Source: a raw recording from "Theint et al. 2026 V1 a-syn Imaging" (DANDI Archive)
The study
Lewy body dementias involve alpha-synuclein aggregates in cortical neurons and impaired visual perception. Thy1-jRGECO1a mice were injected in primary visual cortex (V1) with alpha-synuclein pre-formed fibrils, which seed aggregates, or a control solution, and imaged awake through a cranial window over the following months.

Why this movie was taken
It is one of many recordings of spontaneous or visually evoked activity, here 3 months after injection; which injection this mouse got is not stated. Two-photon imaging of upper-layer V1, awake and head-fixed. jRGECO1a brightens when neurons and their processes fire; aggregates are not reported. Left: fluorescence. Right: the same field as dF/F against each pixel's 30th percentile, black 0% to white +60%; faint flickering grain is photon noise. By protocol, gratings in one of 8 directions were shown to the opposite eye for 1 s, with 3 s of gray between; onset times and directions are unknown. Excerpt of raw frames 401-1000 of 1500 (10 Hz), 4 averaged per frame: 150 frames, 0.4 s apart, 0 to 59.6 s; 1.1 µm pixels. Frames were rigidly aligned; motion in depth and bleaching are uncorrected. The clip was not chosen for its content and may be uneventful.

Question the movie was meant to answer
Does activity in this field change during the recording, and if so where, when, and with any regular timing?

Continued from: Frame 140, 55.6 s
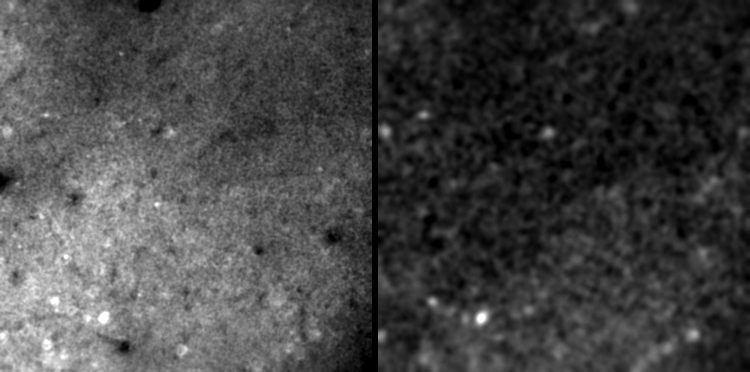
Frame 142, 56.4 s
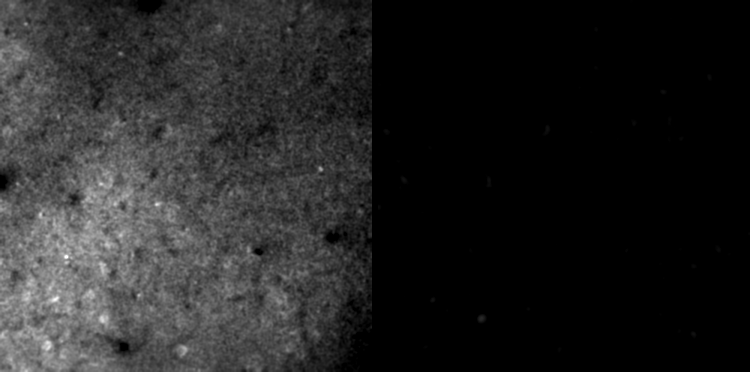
The network's signal falls to one of its deepest lows, probably because shared firing stops and calcium clears. By 56.0 s the neuropil is already easing, mainly in the upper and central parts, while the soma near the lower vessel stays strongly active and an elongated spot to its right strengthens. The upper-centre soma that dominated at 16.0 s also brightens; it was moderately active at 24.0 s, 32 s earlier, which again fits a sequence of eight stimuli.

Within the next 0.4 s the neuropil drops to about 8% below reference, and the soma near the lower vessel keeps only a faint trace. The raw fluorescence dims broadly too, but bright, inactive puncta keep their brightness, so lost collected light is unlikely. The vessel gaps and the lower vessel's side streak remain, so any depth shift is small. A fall below reference after each response suggests that ongoing drive is briefly reduced, perhaps by inhibition.

This collapse comes exactly 4.0 s after the one at 52.4 s, strengthening the rhythm. Its abruptness is within reach of clearance in this mouse line and does not by itself point to movement.

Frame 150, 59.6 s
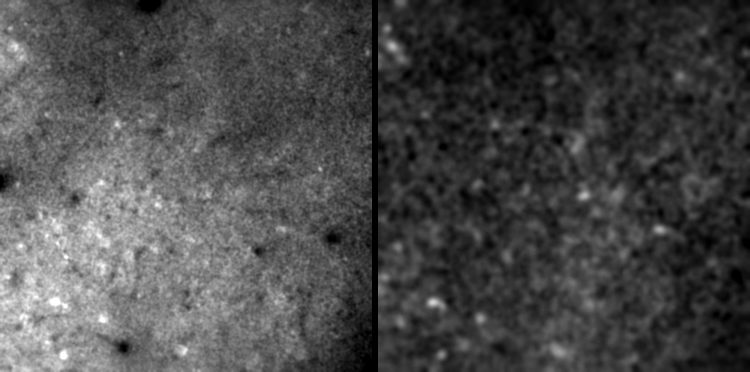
The network goes through another cycle with a small middle rise, and the recurring neuron near the lower vessel fires again. After staying almost dark through 56.8 s, the neuropil makes a modest rise at 57.6 s, sinks by 58.4 s, then lifts field-wide to about 12% above reference by 59.6 s. A low, a smaller rise and a larger rise now follow the collapses at 48.4, 52.4 and 56.4 s, although the time of the middle rise varies. The larger rise is the part that holds to 4 s.

Individual somata are out of step. At 58.0 s, two in the centre and upper centre join a left-hand one as the neuropil is already weakening, and both persist at 58.4 s, suggesting genuine bursts. The left one vanishes within 0.4 s and a different cell close by is bright at 59.2 s, as brief bursts in neighbours would look.

The recurring neuron starts to brighten at 59.2 s and is clearly active now, 4.0 s after 55.6 s, making fifteen consecutive cycles since 3.6 s. Grating-driven firing is the likeliest explanation; without onset times, stimulus-linked arousal or movement signals cannot be excluded as contributors.

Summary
In upper-layer V1, neurons that spike admit calcium, which brightens jRGECO1a until it is cleared. The neuropil, a felt of dendrites and axons, sums this over many cells, so it follows shared drive, while single somata show their own firing. Here the neuropil repeatedly rose and fell. It was high near 3.6, 7.2–7.6, 15.6, 24.0, 28.0, 35.6, 39.6, 43.6, 47.6, 51.6, 55.6 and 59.6 s, weak near 12, 20 and 32 s, with smaller rises between (for example 10.8, 17.6, 22.4, 26.4, 33.6 and 49.6–50.0 s). Most highs ended in a fall within 0.4–0.8 s, often to below reference; the deepest low was at 37.2 s. One soma near the lower vessel fired in all fifteen cycles from 3.6 to 59.6 s. Other somata fired only in some cycles, and their combination tended to return 32 s later. In other Thy1-jRGECO1a mice signals halve in 110–180 ms (PMC6181368), so the fast losses need no other cause. Vessels kept their shape and contrast and inactive puncta did not dim, so depth shifts were small. The movie does not reveal aggregates or the injection given.

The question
Yes. Activity changes throughout, field-wide in the neuropil and locally in scattered somata, and it has a regular 4 s period. The clearest case is the soma near the lower vessel, active near 3.6, 7.6, 12, 16, 20, 23.6, 27.6, 32, 35.6, 39.6, 43.6, 47.6, 51.6, 55.6 and 59.6 s. About 7% of small areas across the field followed 4 s and almost none followed neighbouring periods; a black-screen recording from another mouse showed no such areas. The active set at the peak also resembled the set 32 s later (4.0 and 36.0 s most clearly), the time eight stimuli would take in a fixed order. Two other grating recordings showed this recurrence and the black-screen one did not. The quiet frame at 0.0 s and the raised ones at 28.0 and 51.6 s show the contrast. Grating-driven, partly direction-tuned firing is therefore the likeliest cause. Onset times and directions are still missing, so arousal or movement signals linked to each grating may add to it, and no cell's preferred direction can be named.

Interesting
1. The soma near the lower vessel fired in every cycle, although direction should vary. It may be broadly tuned or respond to any stimulus change or arousal. Fairly sure of the firing: the cell lit up in the same place and the vessel's side streak stayed visible throughout. Test by aligning its trace to directions, pupil and running.

2. Other cells look selective. An upper-centre soma was strongest at 4.0, 16.0, 36.0 and 48.0 s and a lower-centre one at 1.2 and 33.2 s, each with partners 32 s apart. This suggests direction tuning in a repeating order. Moderately sure, since the clip holds fewer than two full sequences. Test with the stimulus log; if the order was shuffled the idea fails.

3. Smaller rises often came about 1.6–2.8 s after the main peak (33.6, 38.0, 42.0, 46.4, 49.6–50.0 and 57.6 s). They could be delayed or offset responses, or spontaneous activity. Low confidence, because their timing varies. Test by lengthening the grating, which should delay only an offset response, and with video, since sounds and images can both evoke small movements that themselves drive brain activity (PMC9905016).

